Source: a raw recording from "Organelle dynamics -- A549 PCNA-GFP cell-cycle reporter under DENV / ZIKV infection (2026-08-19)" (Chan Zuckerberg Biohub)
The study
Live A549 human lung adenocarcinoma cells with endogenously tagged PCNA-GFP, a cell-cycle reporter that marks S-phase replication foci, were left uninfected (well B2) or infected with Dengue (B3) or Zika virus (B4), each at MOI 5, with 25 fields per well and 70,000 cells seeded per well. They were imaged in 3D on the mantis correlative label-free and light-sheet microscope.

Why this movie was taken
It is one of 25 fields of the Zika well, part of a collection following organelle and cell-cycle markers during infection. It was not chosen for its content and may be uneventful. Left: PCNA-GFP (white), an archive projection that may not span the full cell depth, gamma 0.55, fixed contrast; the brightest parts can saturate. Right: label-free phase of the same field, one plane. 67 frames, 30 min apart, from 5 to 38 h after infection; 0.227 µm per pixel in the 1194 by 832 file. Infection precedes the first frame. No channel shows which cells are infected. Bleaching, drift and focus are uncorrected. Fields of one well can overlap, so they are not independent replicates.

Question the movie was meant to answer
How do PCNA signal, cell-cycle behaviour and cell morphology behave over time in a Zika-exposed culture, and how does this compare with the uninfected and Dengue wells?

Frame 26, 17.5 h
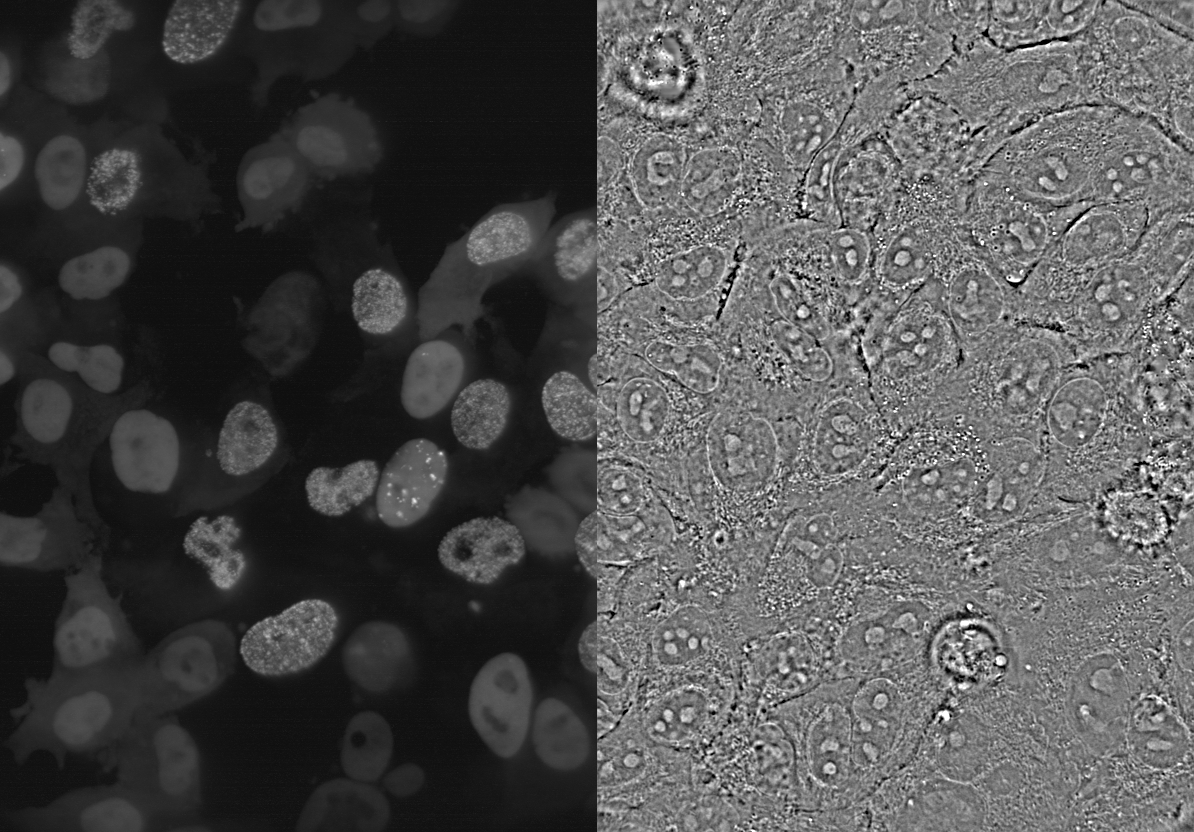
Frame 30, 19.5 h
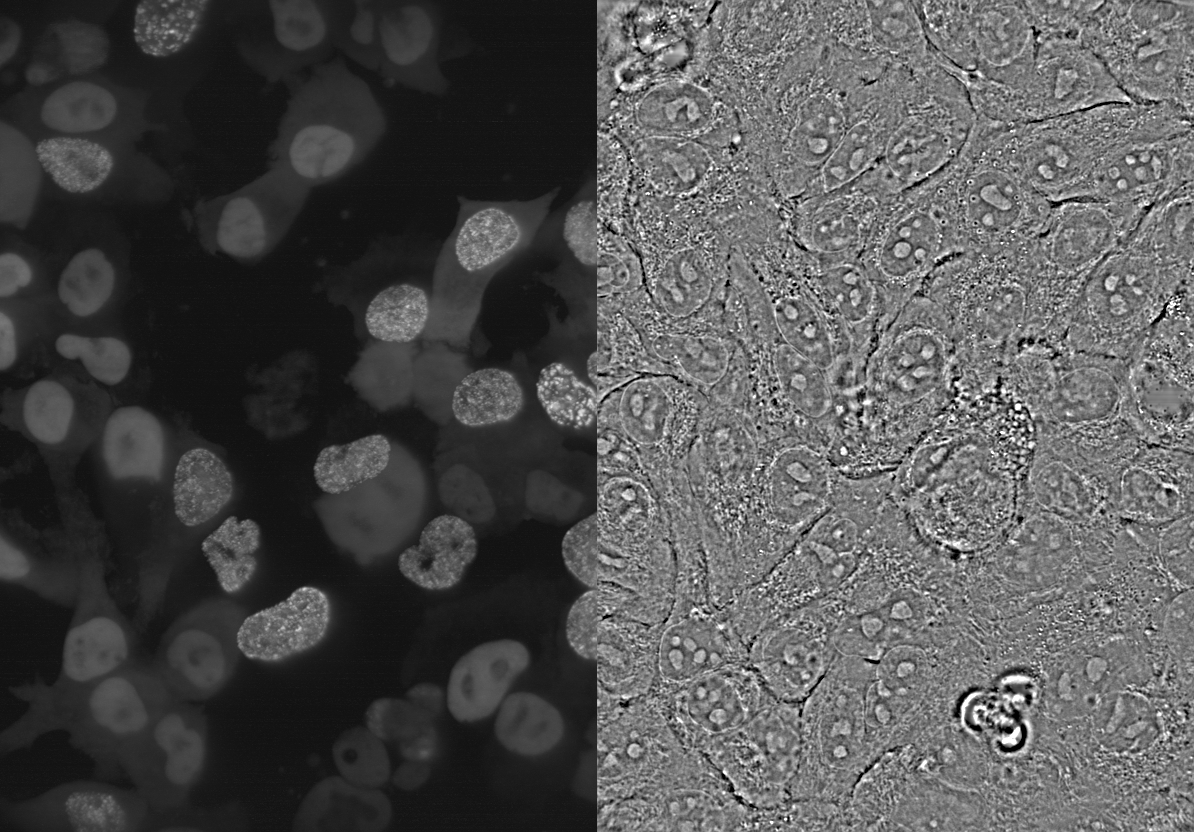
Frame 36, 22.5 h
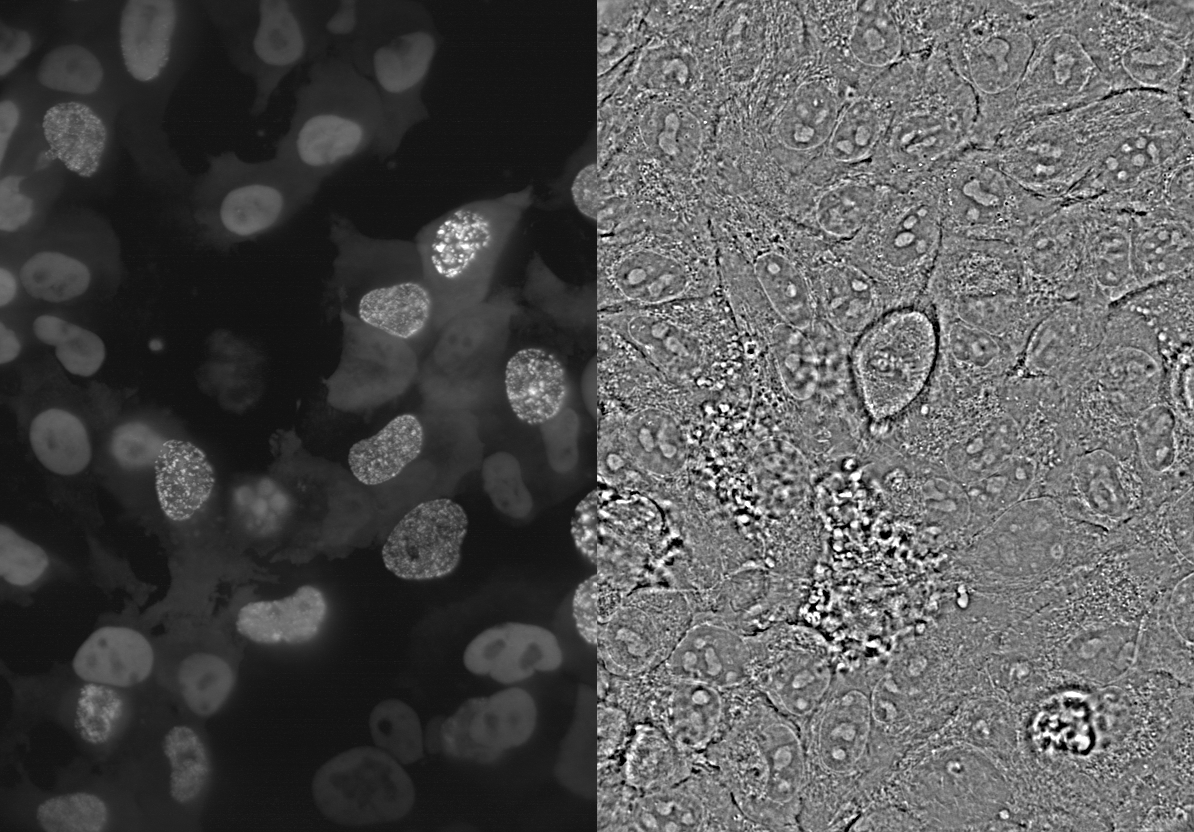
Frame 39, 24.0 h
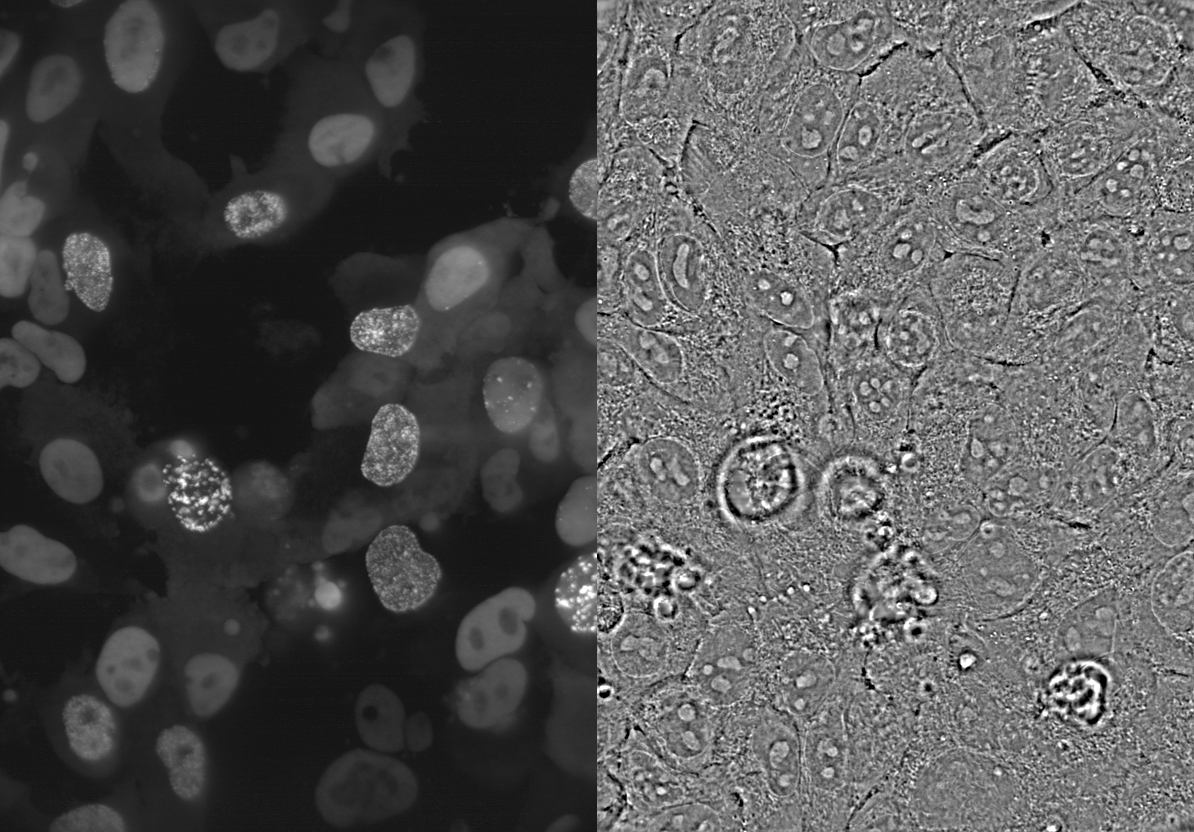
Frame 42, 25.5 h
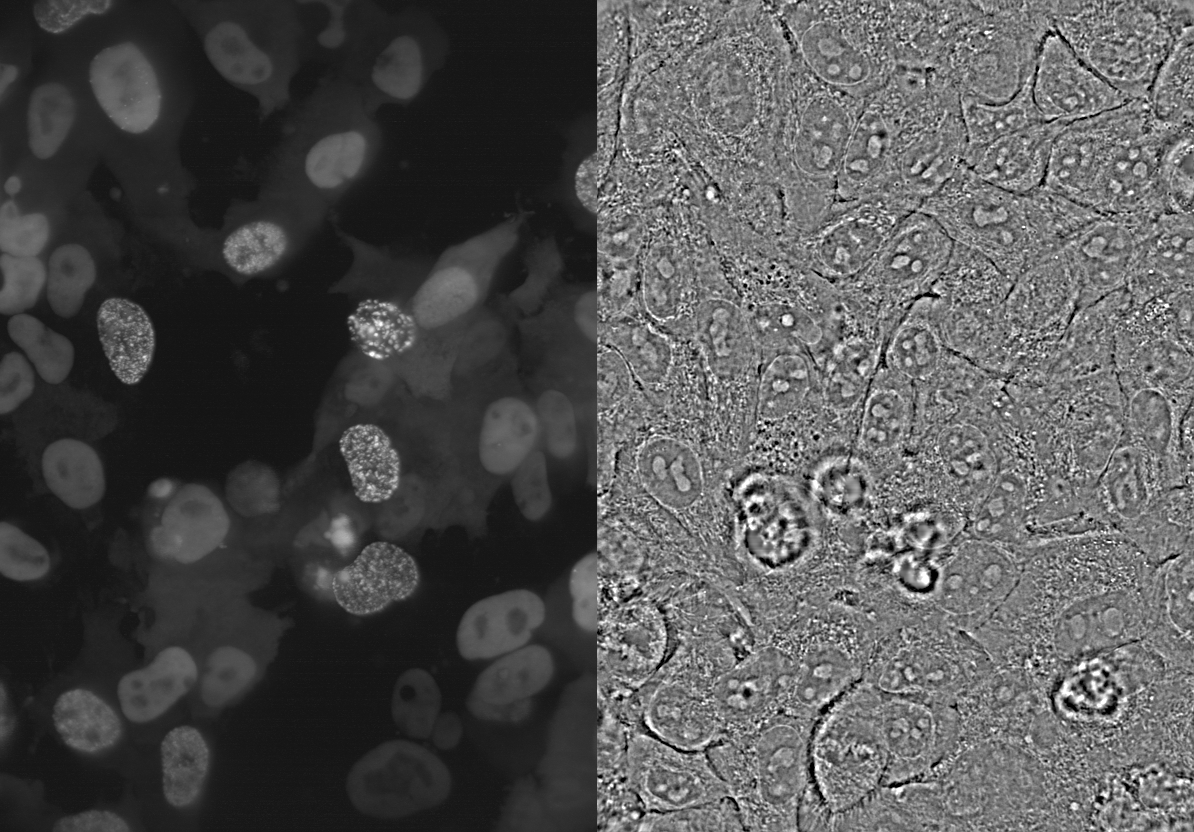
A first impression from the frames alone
One nucleus finishes S at about 20-21 h, then enlarges for about 17 h without dividing. Seen: a top-edge nucleus carries foci at 17.5-20 h and is smooth by 21 h. What appears to be the same nucleus stays smooth, grows into one of the largest and brightest in the field, and neither rounds nor regains foci by 38 h. Inference: prolonged G2 arrest or withdrawal from G2 with a 4N genome is plausible, far beyond the 1-5 h G2 of the cells followed to division. The notes missed it. The notes report uninfected nuclei staying smooth 6.5 to over 12 h after S, so virus specificity is doubtful.

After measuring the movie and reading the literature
A cell copies its DNA but never divides
One cell in the Zika-exposed dish finished copying its DNA about 20 to 22 h after infection and then kept a single, growing nucleus for the remaining 16 to 18 h without dividing, but 8 of 31 followed uninfected cells also failed to divide, so the virus need not be the cause.

What cannot be tested comes first: there is no DNA, cyclin or p21 readout, no infection marker, and the movie ends at 38 h. 'G2', '4N' and 'arrest' are therefore inferences.

What is seen, in one nucleus, holds. It enters S at 5.5-6 h, carries foci to 20 h, loses them over 1-2 h, and remains single and smooth to the last frame. Consecutive fluorescence frames, and phase in all frames 31-56, show no swap, rounding or daughters. Two corrections: growth is measurable only from 24.5 h, because the edge clips it before; it is then 36-38% by three measures, with a steady edge width that argues against defocus, though flattening is not excluded. And small puncta last to 25-26 h.

The interpretation is partly supported. Among scored uninfected nuclei, 23 of 31 divided within about 7 h of S and 8 did not in 8-16.5 h; in two Zika fields 12 of 16 divided and 4 did not (Fisher p=1.0). This small, selected, eye-scored sample would show only a large viral effect, but it gives no support for one. Only one uninfected nucleus was watched as long as the target; another repeated its growth and brightening, 303 to 422 µm² and 1.7-fold. The 14 h S phase is ordinary here.

A by-product may matter more. One hour after S, residual puncta were denser in uninfected nuclei that later failed to divide (AUC 0.93, 8 v 23), and the same setting separated 4 from 19 nuclei in Zika and Dengue fields. Evidence against a clean rule: values overlap at other times and thresholds, one non-dividing uninfected nucleus had none at 1.5 h, main-field t7 was low, the comparison with equally bright nuclei weakens to p=0.12 at 2 h, slow S exit is mixed with true residual foci, and scoring was not blind. Most uninfected cases come from one field. Nuclear size and PCNA amount did not separate the groups.

The mechanism, unfinished replication or repair holding a checkpoint, is untested but has precedent: stress leaves DNA synthesis foci in G2 and delays mitosis (PMC9226383), and long G2 can end in mitotic bypass (PMC7619399). The nearest paper follows PCNA-tagged A549 into p21-dependent G2 arrest under drugs (PMC11876327). What remains new is only the association in untreated cells. No source paper exists. I judge this a real case of a known fate, compatible with uninfected behaviour. Blind, censored scoring of all 25 fields per well would settle whether infection changes its frequency.

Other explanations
1. Zika-induced G2 arrest, about 10% for this cell. For: Zika well, MOI 5. Against: 4 of 16 Zika-field v 8 of 31 uninfected nuclei undivided. A contribution in one cell cannot be excluded.
2. Identity swap or missed mitosis, under 3%. Against: consecutive fluorescence frames, phase in all frames 31-56, no PCNA dispersal, no daughters.
3. Slow G2 that would divide after 38 h, about 15%. For: censored; control U2OS G2 is 8 ± 3 h (PMC7619399). Against: no scored uninfected cell divided later than about 7 h, though only 6 of 31 were watched 10 h or more.
4. Mitotic bypass to a 4N G1-like state: a sub-form of the main explanation, inseparable without cyclin or FUCCI.
5. Projection, focus or edge artefact. Cannot make 16 h without division. Growth is not defocus: edge width stays 3-5 px and the half-maximum area still rises 38%. Flattening or moving within an incomplete projection could account for some area and brightness gain, since volume was not measured. Fixed contrast was linearised from gamma; this smooth nucleus is far from saturation.

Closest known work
Nearest opened: PMC11876327 (passages), A549 with endogenous mRuby-PCNA. Same: cell line, reporter, prolonged p21-dependent G2 arrest. Differs: arrests follow chemotherapy, or aphidicolin (1 of 20 cells in G2); the passages read do not describe growth or residual puncta in untreated cells.
PMC7619399 (opened, passages): replication stress gives long G2, mitotic bypass, genome doubling; induced stress, U2OS/RPE1, FUCCI.
PMC9226383 (opened, passages): mild replication stress leaves EdU foci in G2 and an ATR block to mitotic entry; drug-induced, EdU rather than long PCNA tracking.
PMC12316910 (opened, passages): G2 damage leads to p53/p21-dependent mitotic bypass in RPE1.
PMC5464964 (opened, passages): endogenous PCNA defines S/G2 and mitosis.
PMC5418196 (opened, nothing useful). PMC6156224 and PMC3360651 (abstracts only).
Left as new: only the untreated A549 association between residual PCNA puncta and later failure to divide, which these searches did not find.

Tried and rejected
First segmentation fragmented nuclei with foci; replaced and checked by eye. Growth at 20-24 h rejected as unmeasurable (edge). A dip in uninfected t7 at f48 was a dim frame, not mitosis: field median fell 0.134 to 0.108. Size or brightness after S as a marker of arrest: not significant (area p=0.42, integrated PCNA p=0.12). Long S phase as a marker: not supported, 14 h is ordinary (complete uninfected S 10.5-18.5 h). Virus-specific reading: not supported (4/16 v 8/31). B2_0036 t5 divided and was left out of the earlier 22 for a poor mask; it is now included (23), with results unchanged in direction. Left out of counts: edge losses (B2_0003 t5; B2_0004 t3, t8, t33), dying cells, ambiguous late Zika-field exits.

